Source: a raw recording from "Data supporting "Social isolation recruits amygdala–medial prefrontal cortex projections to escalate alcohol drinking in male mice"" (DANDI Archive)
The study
The authors image neurons of the basolateral amygdala (BLA) or medial prefrontal cortex in male mice before and during social isolation, in a cued drinking task and a resident-intruder task. They ask how isolation and the BLA-prefrontal pathway affect alcohol drinking and neural responses to alcohol and social contact.

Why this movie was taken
It is one of many resident-intruder recordings, made before or after isolation, with or without stimulation. Mouse M2-2 (C57BL/6J), isolated for 14 days, moves freely in its home cage with an unfamiliar juvenile, added roughly 70 s before the clip and present throughout. BLA axon terminals expressing Chrimson receive 20 Hz red light (590-650 nm); the clip lies within the 5-min stimulation period. Prelimbic cortex is imaged by one-photon miniscope through a GRIN lens; GCaMP7f brightens when a neuron is active. Left: background-filtered fluorescence. Right: rise above each pixel's 25th percentile in this clip (a difference, not dF/F). 200 frames, about 0.3 s apart (3 raw frames averaged), 0-59.7 s. Fixed contrast; no motion or bleaching correction by the preparers. Scale and times of social contacts are not recorded; the clip has no stimulation-free baseline. It was not chosen for its content and may be uneventful.

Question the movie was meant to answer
Does activity of prelimbic neurons change during the juvenile's presence with BLA-terminal stimulation after isolation, and if so where and when?

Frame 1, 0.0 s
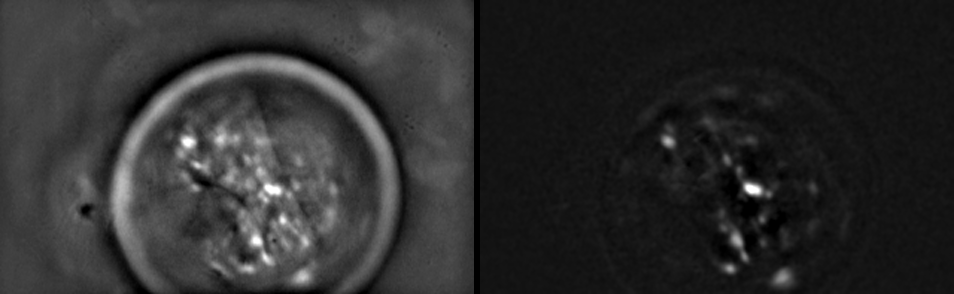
Prelimbic cortex is being sampled here through a GRIN lens, as a population of neurons carrying GCaMP7f, which brightens when spiking lets calcium into the cell body. These neurons normally combine local recurrent excitation and inhibition with long-range input, including glutamatergic axons from the BLA. In other work, 20 Hz BLA stimulation excited some prelimbic neurons directly and suppressed others through feed-forward inhibition (PMC9803354). Red light is driving the Chrimson-expressing BLA terminals at 20 Hz while this mouse, isolated for 14 days, shares its cage with a juvenile, so each cell's activity could reflect the driven input, social contact, movement or ongoing cortical firing.

At this moment activity is sparse and uneven: one neuron near the middle of the lens stands far above its own low level for the clip, so it has probably just fired a burst. A few others are moderately raised, one near the upper-left edge of the cell cluster and several toward its lower part, while most cells sit near their low level. That low level is each cell's own value within the stimulated clip, so a steady elevation caused by the terminal drive would be subtracted away; only changes on top of it can be seen. Some small paired bright and dark patches may be tissue shift, and without a stimulation-free baseline none of this activity can be credited to the BLA input.

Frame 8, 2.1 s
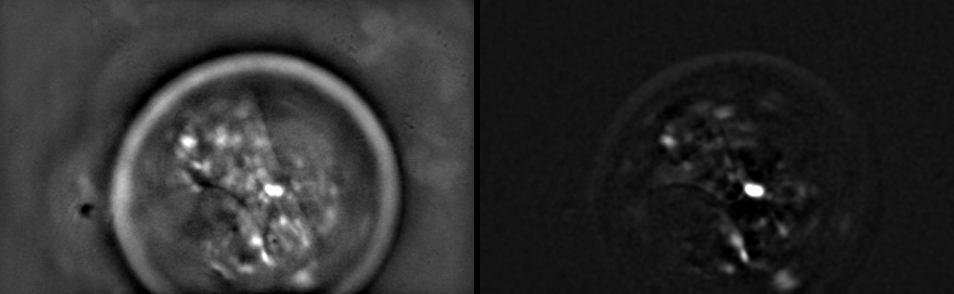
The central prelimbic neuron is still firing, not recovering from a finished burst as I first suggested. Its GCaMP7f signal climbs through these two seconds, by about half at the margin of the cell body where the display does not clip. A rise this long means that new spikes are adding calcium faster than pumps and buffers clear it, because the indicator itself responds within a fraction of a second.

A few other cells become active in the same two seconds. A small cell below and to its right, dim at first, brightens by 0.6 s, peaks around 1.2-1.5 s and then eases, consistent with a brief burst. An already raised cell in the lower cluster climbs until about 1.5 s, and a faint one toward the right edge rises by 1.2 s. The upper-left neuron rises slightly until 0.9 s and then fades a little, as does one of the lowest cells. The darkening around the central neuron is probably a by-product of background filtering, so it is not evidence of surround inhibition.

Steady terminal drive would thus be meeting cells with different inputs or excitability, though social or recurrent input could equally sustain these neurons.

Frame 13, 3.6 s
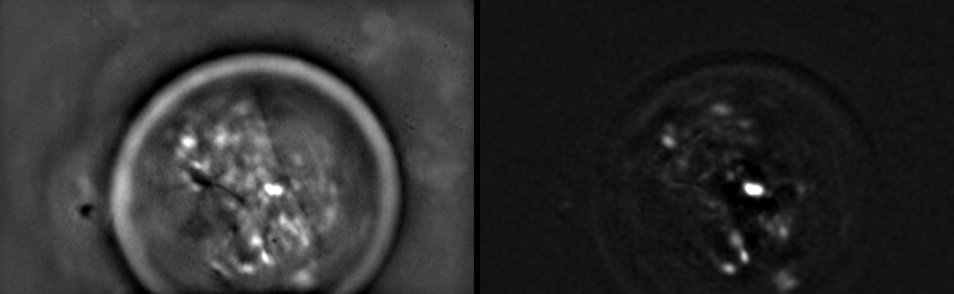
The central prelimbic neuron passes its peak: its cell body still looks saturated, but the unsaturated margin of the cell is brightest at about 2.1-2.7 s and has fallen by roughly 15% by 3.6 s. Its firing has therefore probably slowed, although calcium is still high. How much spiking continues cannot be read from brightness alone; half-decay of GCaMP7f signal was about 0.3 s in mouse visual cortex (PMC10060165), but large calcium loads can clear more slowly.

Activity is spreading to a few lower cells rather than the whole population. One near the bottom of the cluster, dim at 2.1 s, brightens over the next second and stays raised. The small cell below and right of the central neuron did not simply finish a brief burst, as I suggested earlier: it fires again and strengthens to a second peak around 3.3 s. By 3.6 s a fainter patch beside it has also brightened, while the tissue hardly moves, so this is probably another neuron starting to fire.

These staggered onsets during unchanged 20 Hz drive probably reflect local recurrent activity or changing social or motor input, on top of any BLA effect.

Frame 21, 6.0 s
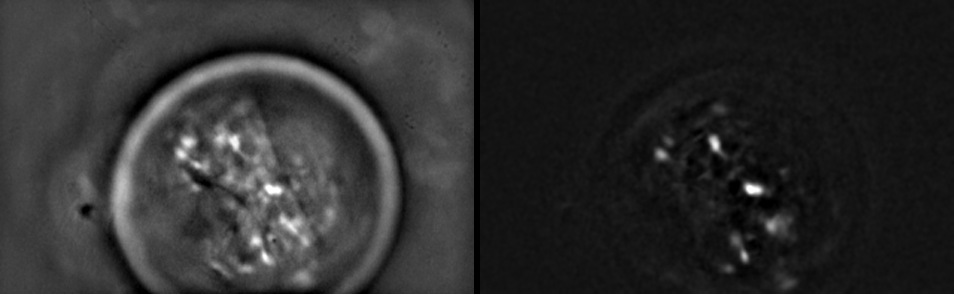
Prelimbic activity is being redistributed among cells rather than rising everywhere. In the upper part of the cluster, a previously quiet neuron begins to brighten at about 4.5 s and climbs strongly by 5.7-6.0 s. A gradual rise over more than a second suggests continued spiking that builds up GCaMP7f signal, not one brief burst. At the upper-left edge, another cell switches on between 5.1 and 6.0 s while the neuron just above it fades, so even close neighbours are driven differently. The tissue shifts most at about 5.1-5.4 s, which may affect faint detail, but these rises outlast it.

The patch beginning at 3.6 s resolves into a compact neuron lying just above the small cell seen earlier. It reaches its peak within about 0.6 s, at 4.2-4.5 s, and then declines, while the small cell fades and a diffuse glow around both persists. Activity here thus passes from one cell to its neighbour, with blurred signal from other depths around them. The lowest cell dims. The central neuron keeps declining: its unsaturated margin is now well below its peak.

This turnover under constant 20 Hz drive probably reflects changing recurrent, social or motor input; BLA input may still set the overall excitability.

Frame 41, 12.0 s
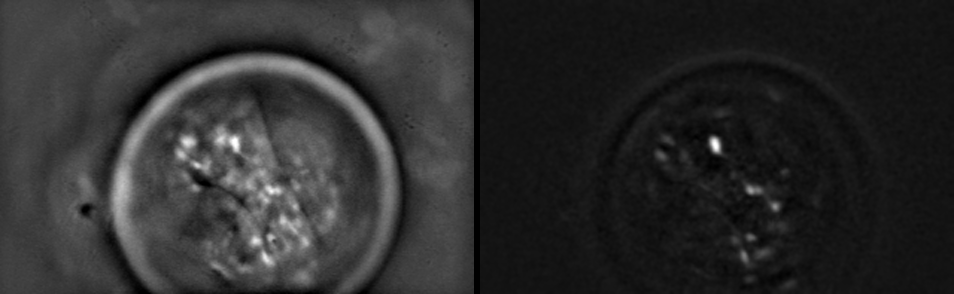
The prelimbic neuron that dominated the opening seconds winds down while the upper neuron takes over as the most active visible cell. The central neuron, in decline since about 3 s, falls to half its peak by about 8 s and stays above its low level at 12.0 s. That is slower than the 2-3 s half-decline of the compact neuron below it, so its firing may be tapering rather than stopping abruptly, although a larger calcium load would also clear more slowly. The upper neuron is at the display limit by 6.9 s and its unsaturated margin holds near its peak until about 10 s, which points to continued spiking.

The upper-left pair fades after about 8 s. The compact neuron below and right of the centre loses its signal, leaving a diffuse glow from out-of-focus cells or neuropil that also wanes. A separate small cell between that patch and the central neuron begins to brighten at about 9.9 s and peaks near 12.0 s, a new onset.

Overall activity is narrowing under unchanged 20 Hz drive. Adaptation, inhibition, changing social or motor input, or simply the clearance of earlier calcium could explain this.

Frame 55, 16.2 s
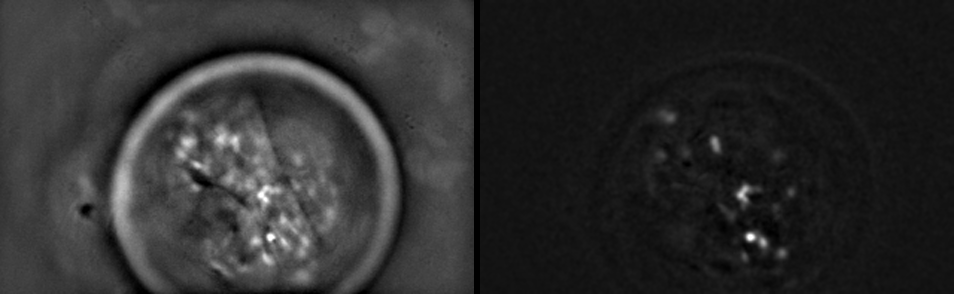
Prelimbic activity is passing to another set of cells, so the narrowing I described at 12.0 s was temporary. The upper neuron leaves the display limit and fades throughout, as do the central neuron and the small cell below and right of it; such multi-second declines could be tapering firing or slow clearance of calcium after a long bout.

Meanwhile a lower neuron climbs in two steps: it jumps between 11.7 and 12.6 s, eases, then rises again from about 13.8 s to the display limit by 14.7 s, so it fires at least two bouts. Its signal is barely lower by 16.2 s. A cell at the lower right also fires twice, near 13.5 and 15.3 s. A close neighbour of the lower neuron joins between 15.6 and 16.2 s. Beside the central neuron, a branched patch switches on between 14.7 and 16.2 s; its right arm coincides with the fading central neuron, and the rest is probably one or more newly active cells, perhaps divided by a vessel's shadow. An upper-left patch brightens from about 14.1 s, and a small cell at the right at 14.7-15.3 s.

Several onsets cluster near 15 s, hinting at a shared social, motor or recurrent drive, although the tissue also shifts then. Continuous 20 Hz terminal drive alone does not explain this timing, but may bias which cells respond.

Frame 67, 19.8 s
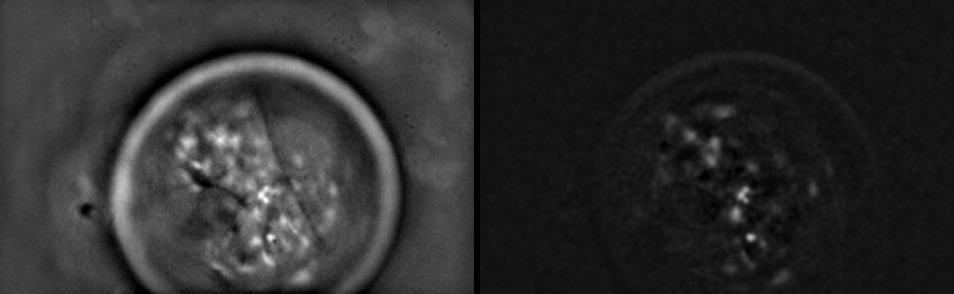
Prelimbic activity is shifting again, from a few strongly active cells to a broader set of weakly active ones. The lower neuron leaves the display limit and declines over about 3 s, and its close neighbour falls to half within 2-3 s, much like other cells here, so these declines may be mostly calcium clearing after firing stopped. The branched patch keeps brightening until about 17.1 s and then dims slowly. Its side arm goes first because that arm is the remains of the central neuron, in decline since the opening seconds. The upper-left patch also fades.

Just below the branched patch, diffuse signal appears at 18.6 s and becomes a compact source by 19.2 s, consistent with a cell firing. A source at the lower-right edge lights up near 17 s and a small one near the right edge from about 18.3 s. By 19.8 s, activity extends beside the upper neuron, whose earlier fade has levelled off, and into nearby upper-left cells. The tissue shifts briefly at about 17.4 s, but is nearly still while these later sources rise.

Such loose, weak co-activation could reflect shared recurrent, social or motor input; unchanged 20 Hz BLA drive does not by itself explain its timing.

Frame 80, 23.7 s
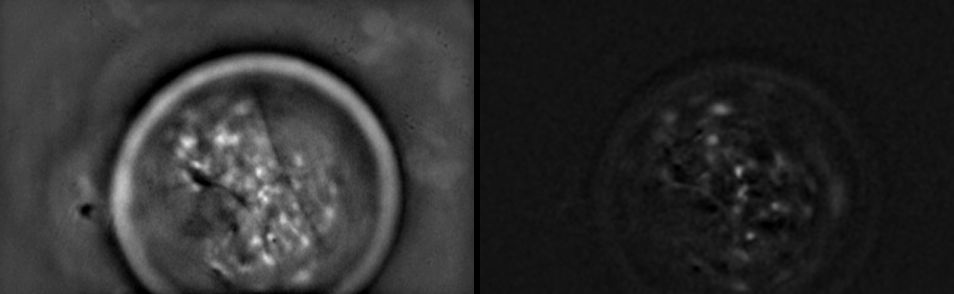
Prelimbic activity stays weak and distributed, with membership still turning over rather than one cell dominating again. A source at the top edge of the cluster brightens gradually from 19.8 to about 21.6 s and holds until 23.1 s, a plateau that requires continued spiking. Among the upper-left cells, one fades by 21.6 s while another further out rises, so that loose co-activation is not moving as a unit.

The branched patch keeps declining. The cell just below it dims at 21.0 s, recovers at 21.6-22.5 s and fades again, probably firing in separate bouts. To its right, another neuron rises from 21.6 s and peaks near 22.5 s; a compact cell just above the branched patch appears by 22.5 s and strengthens at 23.1 s. Vessel-edge streaks at 23.7 s indicate tissue shift, so the wider dimming then may not be reduced firing.

This staggered recruitment again argues against uniform entrainment by the 20 Hz BLA drive, though a modulatory contribution remains possible.

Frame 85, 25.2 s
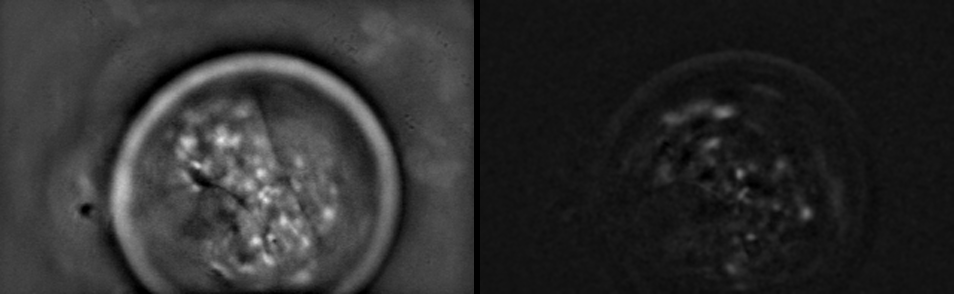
Prelimbic activity remains weak and scattered, and only part of the apparent change reflects firing. The top-edge source stays raised and so has now been active for several seconds, which points to continuing spiking. A band joins it to the upper-left cells from 24.3 s, but the tissue slips downward at the same moment, by about two-thirds of a display pixel in the upper part of the cluster, and dark patches open beneath the band. This is therefore not good evidence that a row of neurons was recruited together.

A neuron at the right side of the cluster is a better candidate for a real onset: it strengthens as a compact spot at 24.9-25.2 s, after the shift. The compact cell above the branched patch weakens after its peak at 23.1 s, and the neuron to the right of that patch also fades, at rates like other cells here, so they have probably stopped or slowed firing.

Turnover thus probably continues under 20 Hz BLA drive, with no population-wide response. The mouse's movement could explain the shift and may also contribute to the firing.

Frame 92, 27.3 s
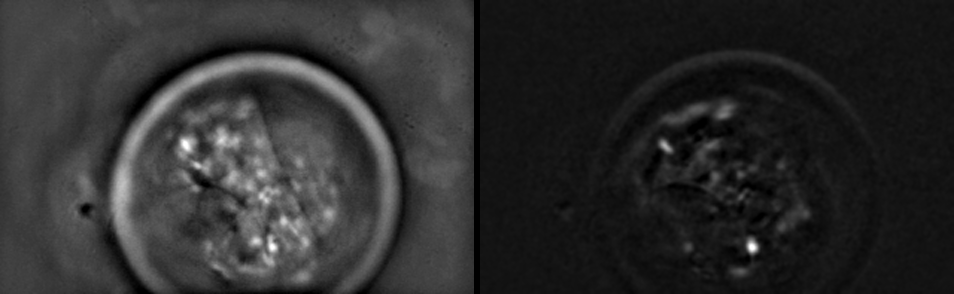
Two prelimbic neurons start firing strongly, one after the other, while most of the population stays weak. An upper-left cell, quiet through 25.8 s, is bright by 26.4 s, peaks around 26.7 s and then eases slightly, consistent with a short burst. As it eases, a lower neuron appears at 27.0 s and reaches the display limit by 27.3 s, so its spiking is adding calcium much faster than in the gradual climbs seen earlier.

The tissue slips further downward from about 26.4 s, most at 26.7 s, sharpening vessel edges, but neither compact rise is explained by displacement: both remain when the shift is allowed for. A thin streak ending in a faint spot at 26.4 s could be a process or a vessel edge, and the spot itself lasts to 27.3 s. The right-side neuron fades from 25.8 s as other cells do.

The top band grows and shrinks with the displacement, so it is mostly the edge of the tissue moving rather than a row of cells. The source at its end is a separate matter: it begins to climb from about 26.7 s.

Onsets this abrupt and selective suggest phasic social, motor or recurrent input, perhaps acting with the 20 Hz BLA drive.

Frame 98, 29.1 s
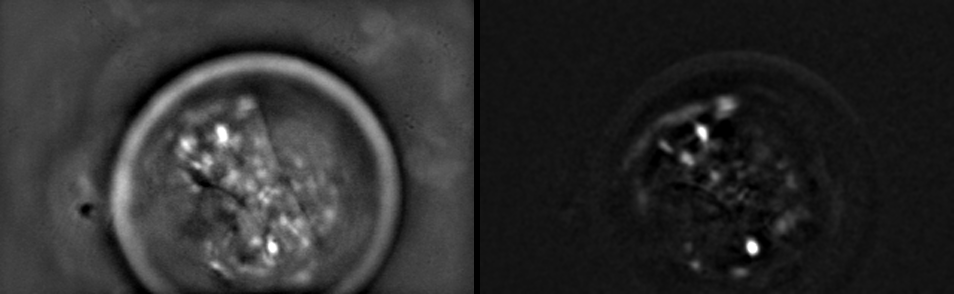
More prelimbic neurons join the lower neuron, making activity stronger but still confined to a few cells. One neuron beneath the top band and another just below and to its left emerge together around 27.6-27.9 s. Both climb through 29.1 s, the first much more steeply, so continued spiking is probably building up their GCaMP7f signal. The source at the end of the top band climbs too, and a small cell at the lower-left edge of the cluster switches on from 27.9 s. Vessel edges hold nearly still meanwhile, so fresh tissue shift does not explain these rises. The shared onset hints at common input or local excitatory coupling, although one coincidence cannot separate these.

The lower neuron still looks saturated, but the unsaturated margin of the cell peaks at about 28.2 s and then declines, so its strongest firing lasted little more than a second. The upper-left cell falls smoothly to about half over 2-3 s, the usual decay here, as expected after a short burst.

Constant 20 Hz BLA drive could raise excitability, but these onsets probably need an additional, changing input.

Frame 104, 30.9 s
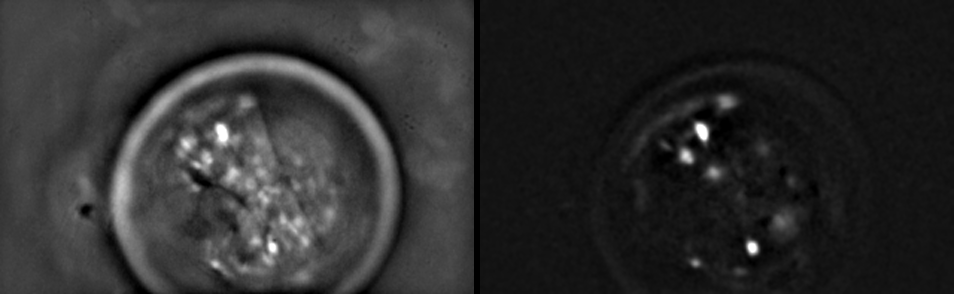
The upper prelimbic neurons build activity to a joint peak at about 30.0-30.6 s. The neuron beneath the top band saturates across most of its cell body, and its neighbour below and to the left climbs until 30.6 s before easing, so both were spiking for roughly 3 s. A third cell, further down toward the centre, already two-thirds of the way up at 29.1 s, steps up again at 30.3 s and peaks with them. The source at the end of the top band peaks at 30.0 s and falls back. On the lower right, a broad, soft patch strengthens too, probably an out-of-focus neuron or mixed neuropil, and the lower-left-edge cell levels off near 30 s.

The steepest climbs come while the tissue holds still; it settles back only after about 30 s, which may sharpen the apparent fall at 30.9 s but does not explain the rises. The upper-left cell continues the smooth decay it began at 26.7 s, and the lower neuron is also in decline.

The staggered onsets and shared peak fit recurrent excitation or a social or motor input that grows and then eases. The 20 Hz BLA drive could support either, but no population-wide response appears.

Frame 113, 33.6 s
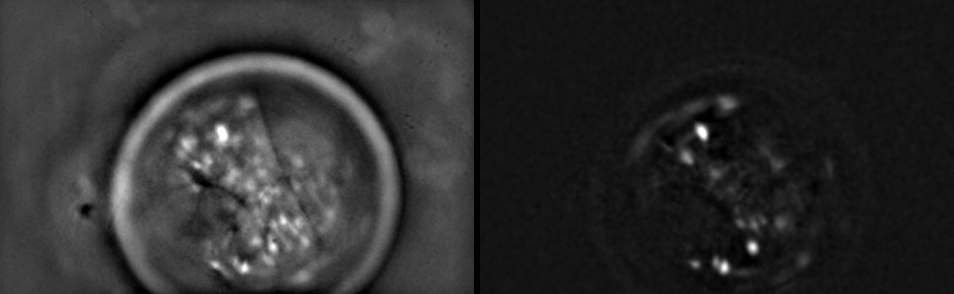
The upper prelimbic group has stopped building, and strong firing is passing to the cluster's lower edge. The neuron beneath the top band stays at the display limit, but its saturated area shrinks. Its neighbour and the third cell toward the centre dim gradually over nearly 3 s, as does the broad lower-right patch. The lower neuron keeps shrinking too, to half its 28 s peak by about 33 s. Waning input, adaptation or inhibition could end these bouts, but much of the slow decline may simply be calcium clearing after spiking has slowed. Any recurrent excitation did not keep the group active.

At the bottom edge, a neuron barely visible at 31.2 s is bright by 31.8 s and climbs to a peak at about 33 s, so its spiking continues for nearly 2 s. A dimmer adjoining lobe may be a second cell.

Near the broad patch, a small source appears at 33.0 s and a row of spots by 33.6 s. The tissue moves only slightly then, and the spots sit at separate fixed places, so these are probably several small cells starting together.

Opposite changes among cells again argue against uniform following of the 20 Hz BLA drive.

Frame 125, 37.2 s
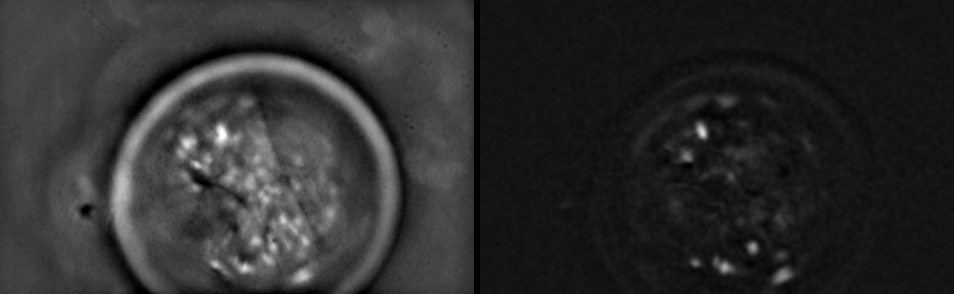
Strong firing in prelimbic cortex keeps winding down in the established cells while a neuron at the lower-right edge of the cluster is recruited. This cell is faint at 33.6 s, climbs from about 34.2 s, is bright by 36.0 s and holds to 37.2 s; the gradual rise suggests sustained spiking. A smaller lobe above it rises until about 36.0-36.6 s, then weakens, so it may be a second cell.

The lower neuron, the bottom-edge neuron and the one beneath the top band all fade over several seconds, as expected if firing slows or stops and the indicator clears its calcium. The row of spots persists past 34.2 s before fading in the same gradual way, which confirms that they are cells. A faint haze spreads through the upper centre, perhaps weak neuropil or out-of-focus activity.

At 37.2 s the upper rim signal drops and a curved streak appears, so displacement probably exaggerates the top band's dimming.

Handover among cells under steady 20 Hz BLA drive again favours changing local, social or motor input.

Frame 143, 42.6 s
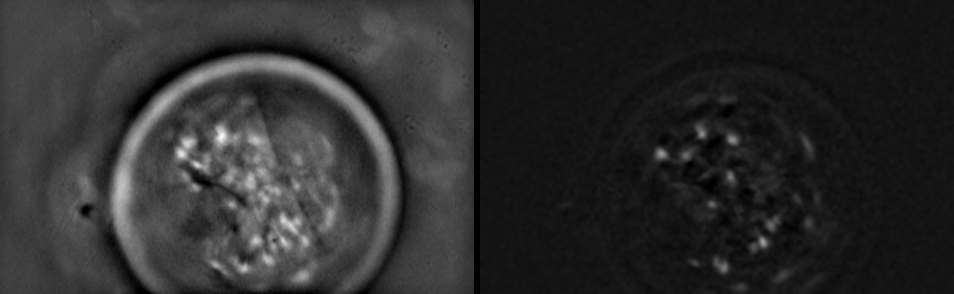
Prelimbic firing keeps leaving the established cells and disperses into many weaker, briefer responders. The neuron beneath the top band, the lower neuron and the lower-right-edge neuron all fade over several seconds. Close below the neighbour that rose with the first at 28 s, a separate source flares abruptly, peaking near 39.3 s when the vessel streaks are relaxed, and is weak by about 40.5 s; the neighbour itself changes little, so this is probably an adjacent cell and not a second bout of the same one.

Two small lower-central cells appear together at 38.1 s and are weak by 39.9 s. A right-lower neuron switches on between 39.9 and 40.8 s and then dims; it lies exactly where a neuron fired at 4.2 s and reaches nearly the same brightness, so the same cell has been recruited again. A cell just below it, which also fired near 16 s, is bright by 42.3 s. In the upper cluster, one cell rises in steps from about 40 s to 42.6 s and another appears at the left edge from 41.7 s, though displacement makes that last onset provisional. The upper-centre haze also fades.

Such short, staggered bouts, drawn partly from cells used before, probably reflect changing local, social or motor input, with 20 Hz BLA drive at most biasing excitability.

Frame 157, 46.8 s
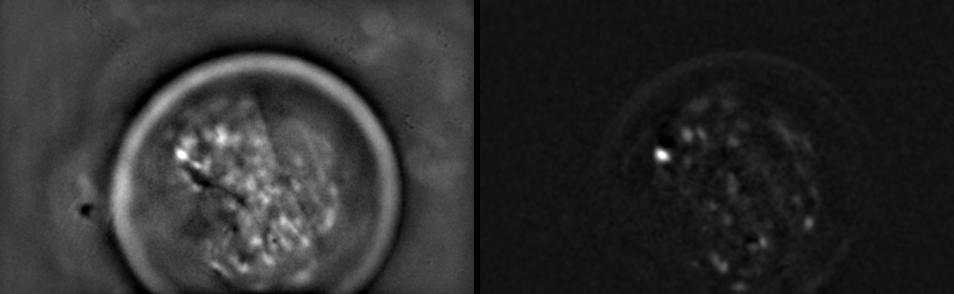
Prelimbic activity is concentrating again in one cell: the left-edge neuron I called provisional at 42.6 s is a real onset. Its signal persists when the vessel-edge streaks relax at 44.1 s, keeps climbing, and reaches the display limit by about 45 s, where it stays. Roughly 4 s of build-up and hold requires continued spiking. It lies at the site of the upper-left cell that switched on near 6 s, so this is probably the same neuron recruited again. The dark patch above it deepens as it brightens, so background filtering probably explains this better than suppression of a neighbour.

Elsewhere, responses are weaker. A right-edge neuron strengthens until about 45.3 s and then eases, and an upper-left cell emerges by 46.5 s. The upper-cluster cell that peaked at 42.6 s fades, as do several lower cells, though relaxing displacement contributes to the general dimming. The small source just right of the left-edge neuron, which flared at 39 s, brightens sharply again at 44.4 s and falls to half within about a second; the tissue moves somewhat then, so a second brief burst is likely but not certain.

Such selective recruitment under 20 Hz BLA drive again suggests cell-specific local, social or motor input.

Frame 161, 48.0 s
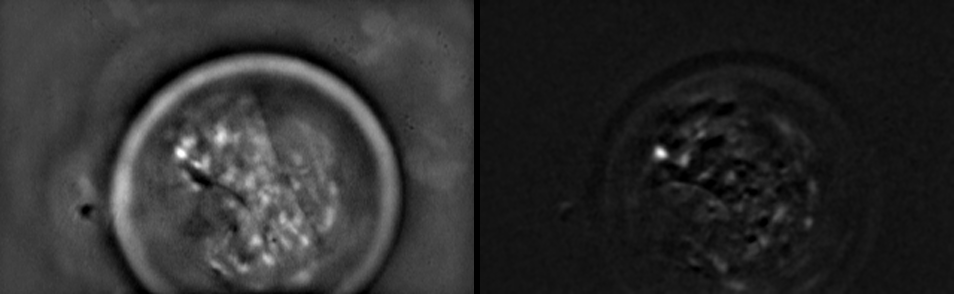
Little neural change can be established over this second, because the whole prelimbic field moves. From about 47.4 s the vessel edge sharpens and paired bright and dark patches spread across the cluster together with changes along the lens rim, which fits tissue displacement, perhaps from the mouse moving, rather than widespread inhibition. Just before the shift is greatest, a small source near the right edge brightens at 47.1 s and then fades, a probable brief response.

The left-edge neuron remains the most active visible cell throughout. Its saturated core shrinks somewhat by 48.0 s and its unsaturated margin falls as well, so its firing may be starting to slow, although displacement could also contribute. The dark patch above it weakens faster than the neuron itself, so background filtering alone does not explain that patch as I proposed; position shift probably contributes.

The small source just right of this neuron brightens again with the vessel streaks, so this bout cannot be separated from the shift. The upper-left cells' dimming is equally uncertain. Nothing here shows a population-wide response to the 20 Hz BLA drive.

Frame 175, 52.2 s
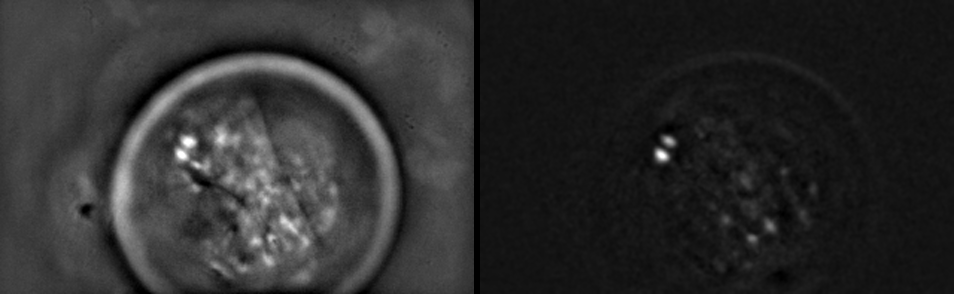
Two neighbouring prelimbic neurons now dominate the visible activity. A cell just above and right of the left-edge neuron, silent at 48.6 s, is bright by 49.5 s and stays so to 52.2 s, easing slightly after 50.7 s. Its signal holds when vessel streaks relax at 50.1 and 52.2 s, so sustained spiking is credible. It lies close to the upper-left neuron that was raised when the clip opened, so this may be the same cell active again. The left-edge neuron dims as this partner appears, then rebounds to the display limit by 51.6 s; the slowing I suspected was temporary. Background filtering around the new bright cell may exaggerate that dip, so it is not evidence of mutual inhibition.

The small source right of the left-edge neuron peaks at 48.9 s, when the streaks have relaxed, and is nearly gone by 50.4 s, so it did fire a brief burst.

Several lower cells brighten at 52.2 s, one already faint at 50.7 s, but a shift in the rim makes their timing provisional. Such local pairing probably reflects shared or recurrent input, with the steady 20 Hz BLA drive at most permissive.

